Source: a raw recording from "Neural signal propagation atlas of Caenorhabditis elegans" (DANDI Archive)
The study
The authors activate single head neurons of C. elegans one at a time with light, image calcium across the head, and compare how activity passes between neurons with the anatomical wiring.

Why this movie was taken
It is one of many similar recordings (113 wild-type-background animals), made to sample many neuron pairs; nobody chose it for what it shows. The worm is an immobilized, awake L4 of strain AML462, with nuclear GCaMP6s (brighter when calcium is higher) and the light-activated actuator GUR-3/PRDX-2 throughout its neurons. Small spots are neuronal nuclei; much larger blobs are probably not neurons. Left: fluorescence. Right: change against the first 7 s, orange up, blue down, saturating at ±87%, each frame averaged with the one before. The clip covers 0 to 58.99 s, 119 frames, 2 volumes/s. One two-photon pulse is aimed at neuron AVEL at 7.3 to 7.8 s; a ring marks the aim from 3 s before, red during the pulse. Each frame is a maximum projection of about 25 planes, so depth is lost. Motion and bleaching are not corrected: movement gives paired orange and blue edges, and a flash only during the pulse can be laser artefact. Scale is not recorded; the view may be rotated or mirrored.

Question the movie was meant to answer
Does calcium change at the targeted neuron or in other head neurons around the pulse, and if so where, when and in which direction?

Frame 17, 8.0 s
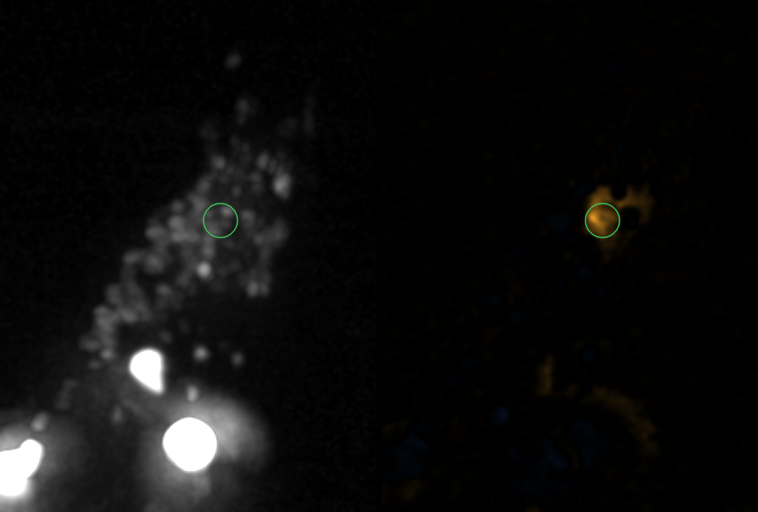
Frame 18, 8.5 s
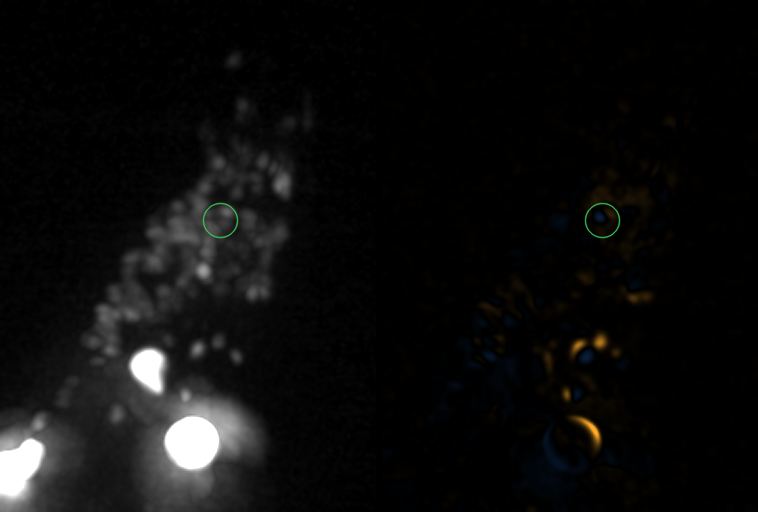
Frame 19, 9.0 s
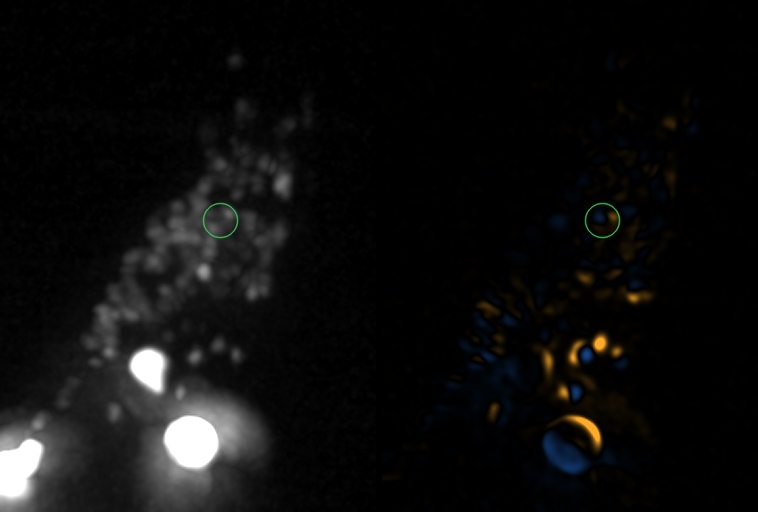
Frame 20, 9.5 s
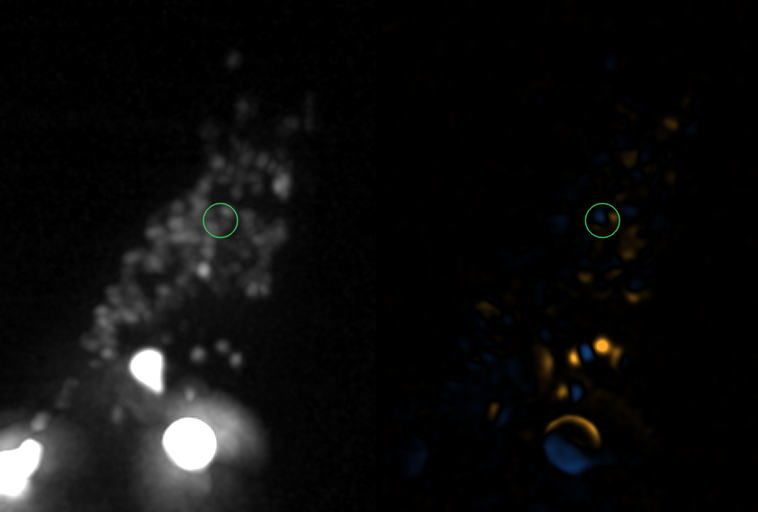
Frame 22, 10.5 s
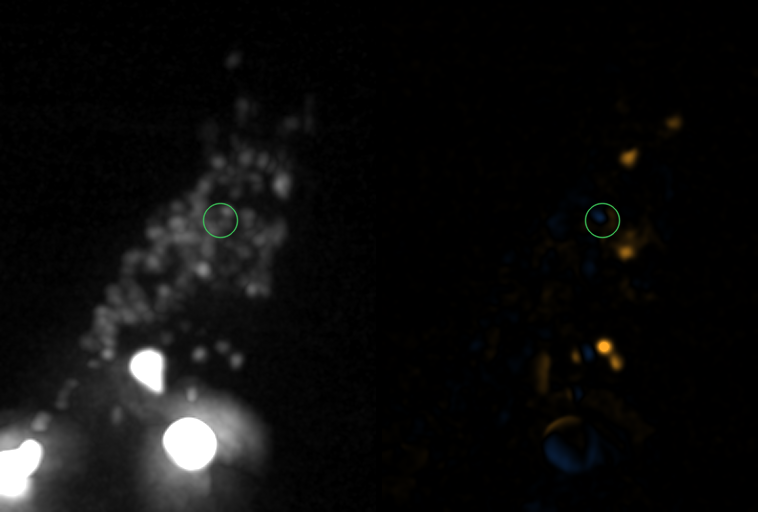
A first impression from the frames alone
A neuron near AVEL loses signal almost as soon as the pulse ends, stays low for about 35 s, then recovers. Seen: the change view has a faint dip at this nucleus by 8.0 to 8.5 s. It is still there at 9.0 to 12.0 s, before the slow riser appears at about 13 s. It deepens to 40-50% down by 35 to 43 s and recovers to within about 10% by 56 s. My notes first described it at 17.5 s as the partner of the slow riser, but the earlier frames show the dip came first. Known: bleached reporter would not recover like this, and the ganglia here are nearly still. Inference: this could be an inhibitory response to the pulse, or a neuron switching state as AVE-linked neurons become active. The earliest dip is weak and each change frame includes the previous volume, so an onset within 1 s is tentative.

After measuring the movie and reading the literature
Neuron dims while some others brighten
After a laser pulse aimed at one worm neuron, one nearby neuron in one recording lost about 40% of its calcium signal for roughly half a minute and then recovered, while several other neurons brightened and faded, but nothing shows that the pulse started the dimming.

The tests that would settle cause, namely repeating AVE pulses, a no-pulse stretch of the same worm, a plane-resolved trace and naming the cell, could not be run. What follows concerns one nucleus of 59, after one pulse, in one movie.

This neuron, a few cell widths from the AVEL aim point, dims and recovers. Measured in the fluorescence panel without frame averaging, it is 31% down at 17-25 s, 38% down at 30-43 s and 9% down at 55-59 s. Local drift is at most a quarter pixel, most neighbours are flat, one adjacent nucleus dims by 15%, and the size of the measuring disc hardly matters. Bleaching would not recover. Maximum projection could mix depths, but is unlikely to give a 30 s dip confined to one nucleus. The fluorescence change is real and most likely calcium.

Its prompt onset is not established. A step near 8.5 s followed by another at 17 s fits no better than a slow ramp beginning before the pulse, and the trace rebounds almost to baseline at 10.5-11 s. Among 24 preselected quiet nuclei such an early drop is rare (0.35% of windows). Over all 59 nuclei it occurs in 6.7% of sham windows, three other nuclei drop more at this pulse, and the five other movies give 0.15-5.9%. Only 7 s of baseline were recorded in the clip. A direct inhibitory link from AVEL is therefore unproven.

The main dip coincides with other activity. Two nuclei start rising at 8.5-9 s; further ones begin at 11-20.5 s, peak at 24-29 s and mostly fade by 50-55 s. The dim neuron falls and recovers over this episode, trailing the late risers by 4-6 s. Correlations with individual risers reach -0.79, but four of 59 nuclei are as strongly anticorrelated with the riser average, and that average contained one wrongly matched nucleus. I favour a tonically active cell going down during a network episode, at about 60%; spontaneous change remains a serious rival. Pulse causation and inhibition are inferences. A spot in the ring loses a third of its light permanently, so activation of AVEL itself is not shown.

None of five other movies targets AVE. Recovering dips appear in two (2 of 49 and 9 of 93 nuclei) and not in three (0 of 39, 51 and 38), so they are not peculiar to AVE pulses.

The nearest paper opened is the source: it reports inhibition in 11% of significant connections, expected only in tonic cells, and responses that vary in sign. Opposing forward and reversal groups are known, and a tyramine-gated chloride channel offers a delayed route. Only this single unidentified example is left as new.

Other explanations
1. Spontaneous drift or state change of a tonic neuron, unrelated to the pulse (about 24%). For: pre-pulse ramp fits as well; similar or deeper dips in the URXL movie; early drops this size are common at sham times. Against: no such dips in 3 of 5 movies; timing overlaps the risers.
2. Direct fast inhibition from AVEL within about 1 s (about 11%). For: step fit at 7.0-8.5 s; 0 of 24 quiet nuclei drop more at the pulse. Against: rebound at 10.5-11 s; most depth arrives at 17 s; 3 of 59 nuclei drop more at the pulse; 6.7% of sham windows match it.
3. Movement, focus, projection or overlap (about 4%). For: brief twitch at 8.5-9 s; maximum projection hides depth, and adjacent (235,180) dims 15% too, though its edge may simply share light. Against: drift at most 0.25 px, other neighbours flat, ROI-independent; slow-riser light would raise the signal.
4. Photobleaching (<1%). Against: recovery.

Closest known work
PMC10632145 (opened, passages): nearest; same preparation and method, inhibition of tonic neurons reported; differs in averaging trials and naming cells. What is left as new is only this single unidentified example.
PMC12768384 (opened, passages): forward neurons (AVB, RIB, RID) anticorrelated with reversal neurons (AVA, AVE, RIM, AIB) in whole-brain data; same kind of opposing pattern; differs as modelling without an AVE pulse.
PMC4562599 (opened, passages): tyramine from RIM opens the chloride channel LGC-55 on AVB and RMD/SMD, a possible delayed inhibitory route; differs as no calcium dip after AVE activation was found in what I read.
PMC10617738, PMC3788333 (search results only, not opened): inhibition or synapse polarity in the locomotion circuit.

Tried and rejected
Drift or edge artefact, bleaching (recovery), bleed from the slow riser (wrong sign), common-mode decline (median about flat): not supported.
A first dip-and-recover detector missed even this nucleus and was discarded; the revised one finds it.
The quiet-nuclei null (0.35%) proved too favourable because nuclei were preselected; its 576 windows include the one at the pulse. The all-nuclei version (6.7%) includes decays of evoked risers and dim nuclei, so it is too harsh; the truth lies between. The t test in a check (p about 0.0002) ignores baseline trend and autocorrelation and is not relied on.
The claim that the dip mirrors the risers specifically: weakened by a check (4 of 59 equally anticorrelated).
Display treatment: the change view averages two volumes and could smear the onset by 0.5 s; I used the un-averaged panel. The clip has only 7 s of baseline, too short to exclude an ongoing decline. Maximum projection could mix depths.

